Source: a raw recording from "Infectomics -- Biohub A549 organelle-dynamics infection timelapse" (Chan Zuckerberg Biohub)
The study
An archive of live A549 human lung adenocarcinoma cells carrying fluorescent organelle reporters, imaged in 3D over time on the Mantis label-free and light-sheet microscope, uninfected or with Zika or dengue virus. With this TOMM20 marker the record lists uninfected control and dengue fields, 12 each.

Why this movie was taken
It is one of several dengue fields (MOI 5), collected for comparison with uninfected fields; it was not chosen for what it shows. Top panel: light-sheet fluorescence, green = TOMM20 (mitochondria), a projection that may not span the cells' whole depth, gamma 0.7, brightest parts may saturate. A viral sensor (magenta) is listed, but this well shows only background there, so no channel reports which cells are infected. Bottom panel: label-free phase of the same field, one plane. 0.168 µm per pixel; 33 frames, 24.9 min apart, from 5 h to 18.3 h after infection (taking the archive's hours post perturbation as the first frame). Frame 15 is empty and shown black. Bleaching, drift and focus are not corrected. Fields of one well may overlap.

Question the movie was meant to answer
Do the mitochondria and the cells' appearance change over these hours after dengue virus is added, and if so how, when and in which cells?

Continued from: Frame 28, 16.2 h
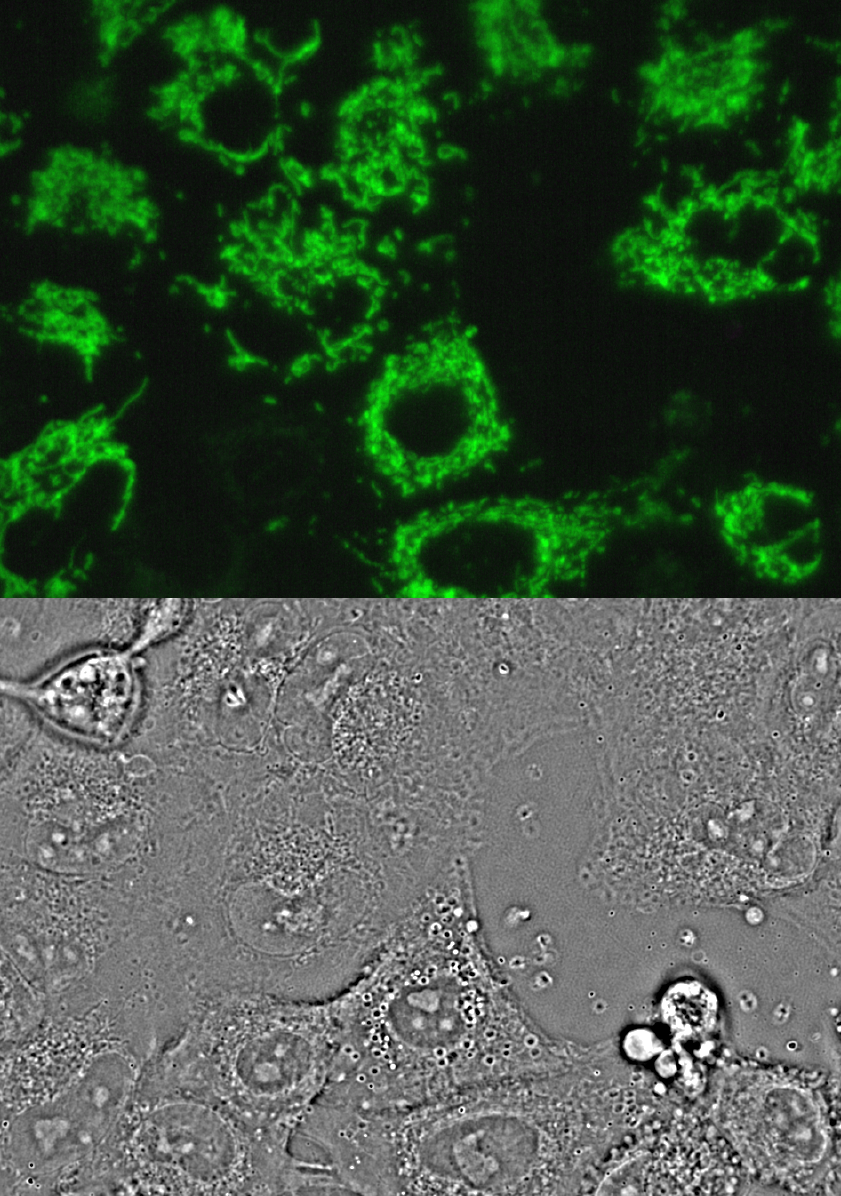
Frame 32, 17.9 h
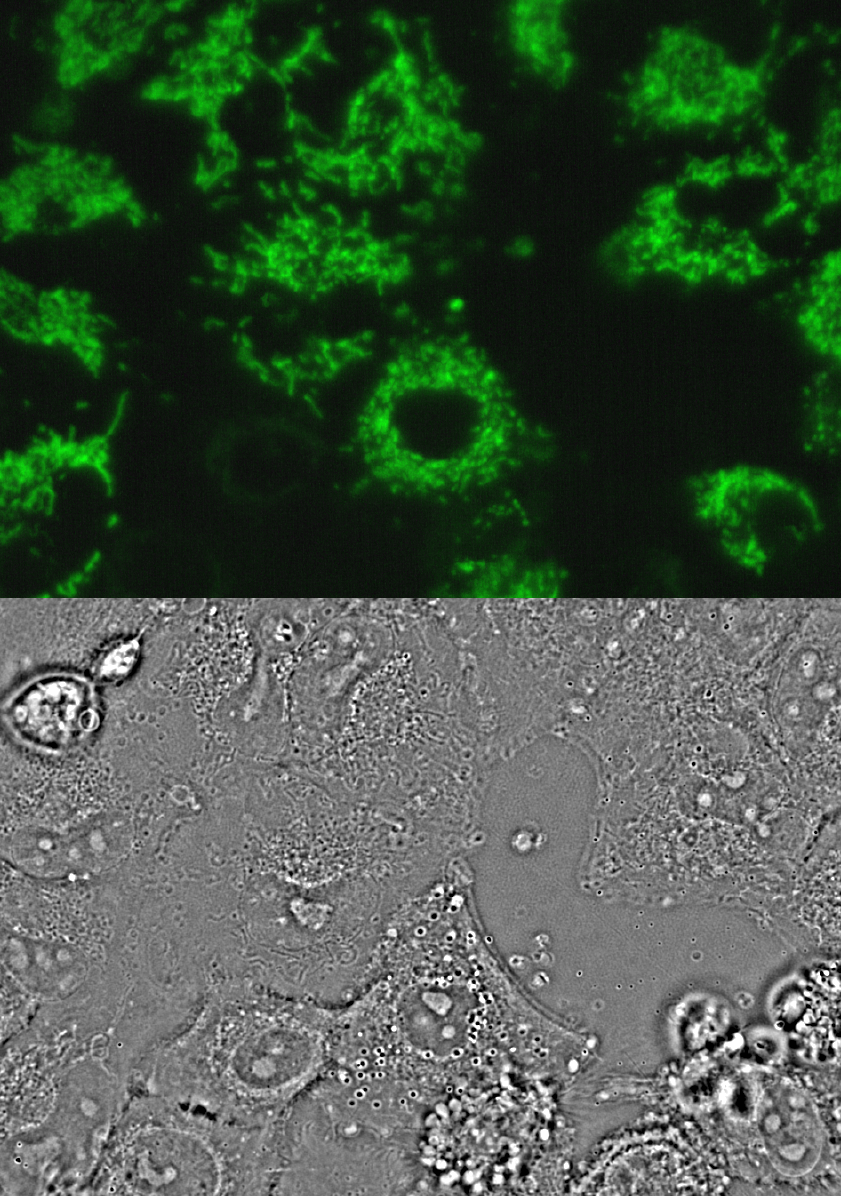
The cell just below the spindle cell collapses abruptly. At 16.2 h it was flat, with a clear nucleus and a mitochondrial ring. By 17.1 h many of its mitochondria were separate short pieces, though that frame's sharper focus may exaggerate the change. By 17.5 h it is a thick body covered in granular blebs, with only scattered TOMM20 dots and a patch of signal near its edge. In other apoptotic cells, DRP1-driven fission accompanies BAX/BAK permeabilization before caspases and actomyosin drive blebbing; that probably applies here. The cell that divided earlier stayed smooth when round and kept mitochondria throughout it, which makes mitosis unlikely, but some of this cell's mitochondria may have left the imaged depth.

Another blebbing mass enters at the right margin from 16.6 h, its origin unseen, so dying or collapsed cells now gather near the lower right; infection cannot be assigned. The spindle cell spreads its granules toward the vacated space and keeps a mitochondrial ring, now mostly of short pieces. A bright TOMM20 dot at its tip, present since 12.9 h, coincides with a refractile granule, perhaps an engulfed or detached fragment. The central cell still has long tubules at 17.1 h, so fragmentation is not shared. The collapsed upper-left cell rounds up, shortens its long process and is joined by a narrow neck to a second oval body.

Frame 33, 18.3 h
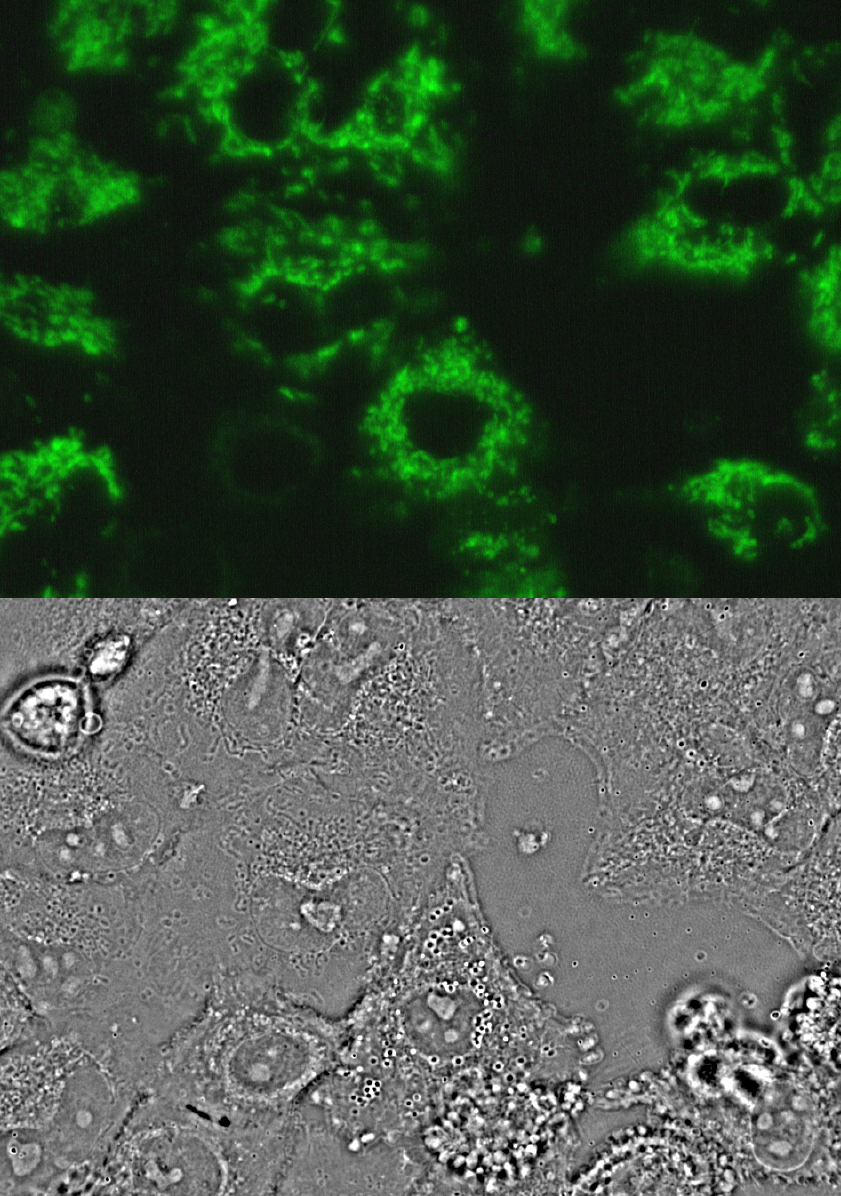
The central cell redistributes its mitochondria toward the nucleus. The broad tubular patch on its upper flank thins out, and the remaining signal follows the nuclear edge and a more continuous strand on the far side. Softer focus here means the blurred pieces are not evidence of fragmentation. The triangular cell at the lower left no longer shows the straight tubule it had projected outward, through retraction or focus loss.

The collapsed cell below the spindle cell stays thick and blebbed with scattered TOMM20 pieces, so death remains likelier than mitosis, though 25 min is a short test. The spindle cell keeps its mitochondrial ring and granules, but its gap-side margin turns from a smooth arc to an irregular edge with small bleb-like bodies, perhaps early retraction or debris from its neighbour. The collapsed upper-left cell is still a shrunken, vacuolated body held by pointed processes, with no network restored.

By 18.3 h, then, changes remain cell-specific: most residents keep their networks while a few, near the lower right and at the upper left, have collapsed. Without an infection readout or control field here, dengue cannot be assigned as the cause.

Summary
These A549 cells continually reshape their mitochondria: transport along microtubules places them, while the balance of fusion and fission probably sets their length. At 5.0 h most labelled cells held tubular networks around or beside the nucleus, although one gap-edge cell was already clumped. Through 8.3 h they moved these networks around shifting nuclei without a shared change in form. The paler left-hand cell drew in by 10.0 h and two daughters occupied its place at 11.2 h; its short mitochondria at 10.4 h fit mitotic fission. The granule-filled spindle cell withdrew its long apical tubules at about 12 h, leaving a perinuclear ring whose pieces look shortest from 17.1 h. The central cell repeatedly lost and regained its far-side strand; the triangular cell had shorter pieces at 10.0 h but extended long tubules at 16.2 h. Three cells collapsed in view: a TOMM20-poor cell beside the gap blebbed from about 11 h and broke into spheres by 16.2 h; the large upper-left cell lost its visible nucleus and network between 12.5 and 12.9 h; and the flat cell below the spindle cell collapsed by 17.5 h, leaving scattered TOMM20 pieces.

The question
Partly. Mitochondria and cell appearance do change, mostly in individual cells and at different times. The strongest changes are the abrupt collapses with loss of TOMM20 signal, in the upper-left cell (12.5 versus 12.9 h) and below the spindle cell (16.2 versus 17.5–18.3 h), where death is likelier than mitosis. Among survivors, shortening is modest and can reverse. Across this field the resolvable mitochondrial pieces were about 15% shorter late than early, but two uninfected fields shortened by a similar amount (13–17%), so this drift is not evidence for dengue; focus and bleaching limit its precision. Other flat cells collapsed in a second dengue field of this well by 15.0 h and at 17.0 h, whereas no clear collapse was seen in the two uninfected fields checked, apart from one cell still ambiguous between division and collapse at the end. That is suggestive only: one well per condition, few cells and fewer control cells. No readout here marks infected cells. In A549 cells, impaired mitochondrial fusion with dengue was shown at 24 h (PMC4696832), so the movie may end too early for such effects.

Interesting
1. The upper-left cell loses its network within 25 min, blebs, then by 15.0 h becomes a smooth, vacuole-filled body with a dim, diffuse TOMM20 glow. Confidence is good that the resident itself collapsed, but lower that lost signal means mitochondrial breakdown rather than lifting out of the imaged depth. Faster imaging through full depth with annexin V, a permeability dye and a membrane-potential dye would test it.

2. Collapses are scattered in time and place: beside the gap from about 11 h, upper left at 12.9 h, lower right at 17.5 h. Local infection, signals from dying neighbours, weak attachment or light stress could explain them; chance could too. Caspase and viral reporters, mapped across infected and control fields, would separate these.

3. The spindle cell keeps its refractile granules while its mitochondria withdraw to a ring. They could be lipid droplets, endolysosomes or vacuoles. Granule-rich cells also occur in uninfected fields, so granules alone do not indicate infection. Lipid and lysosome dyes with dengue NS3 or envelope staining would test any link.

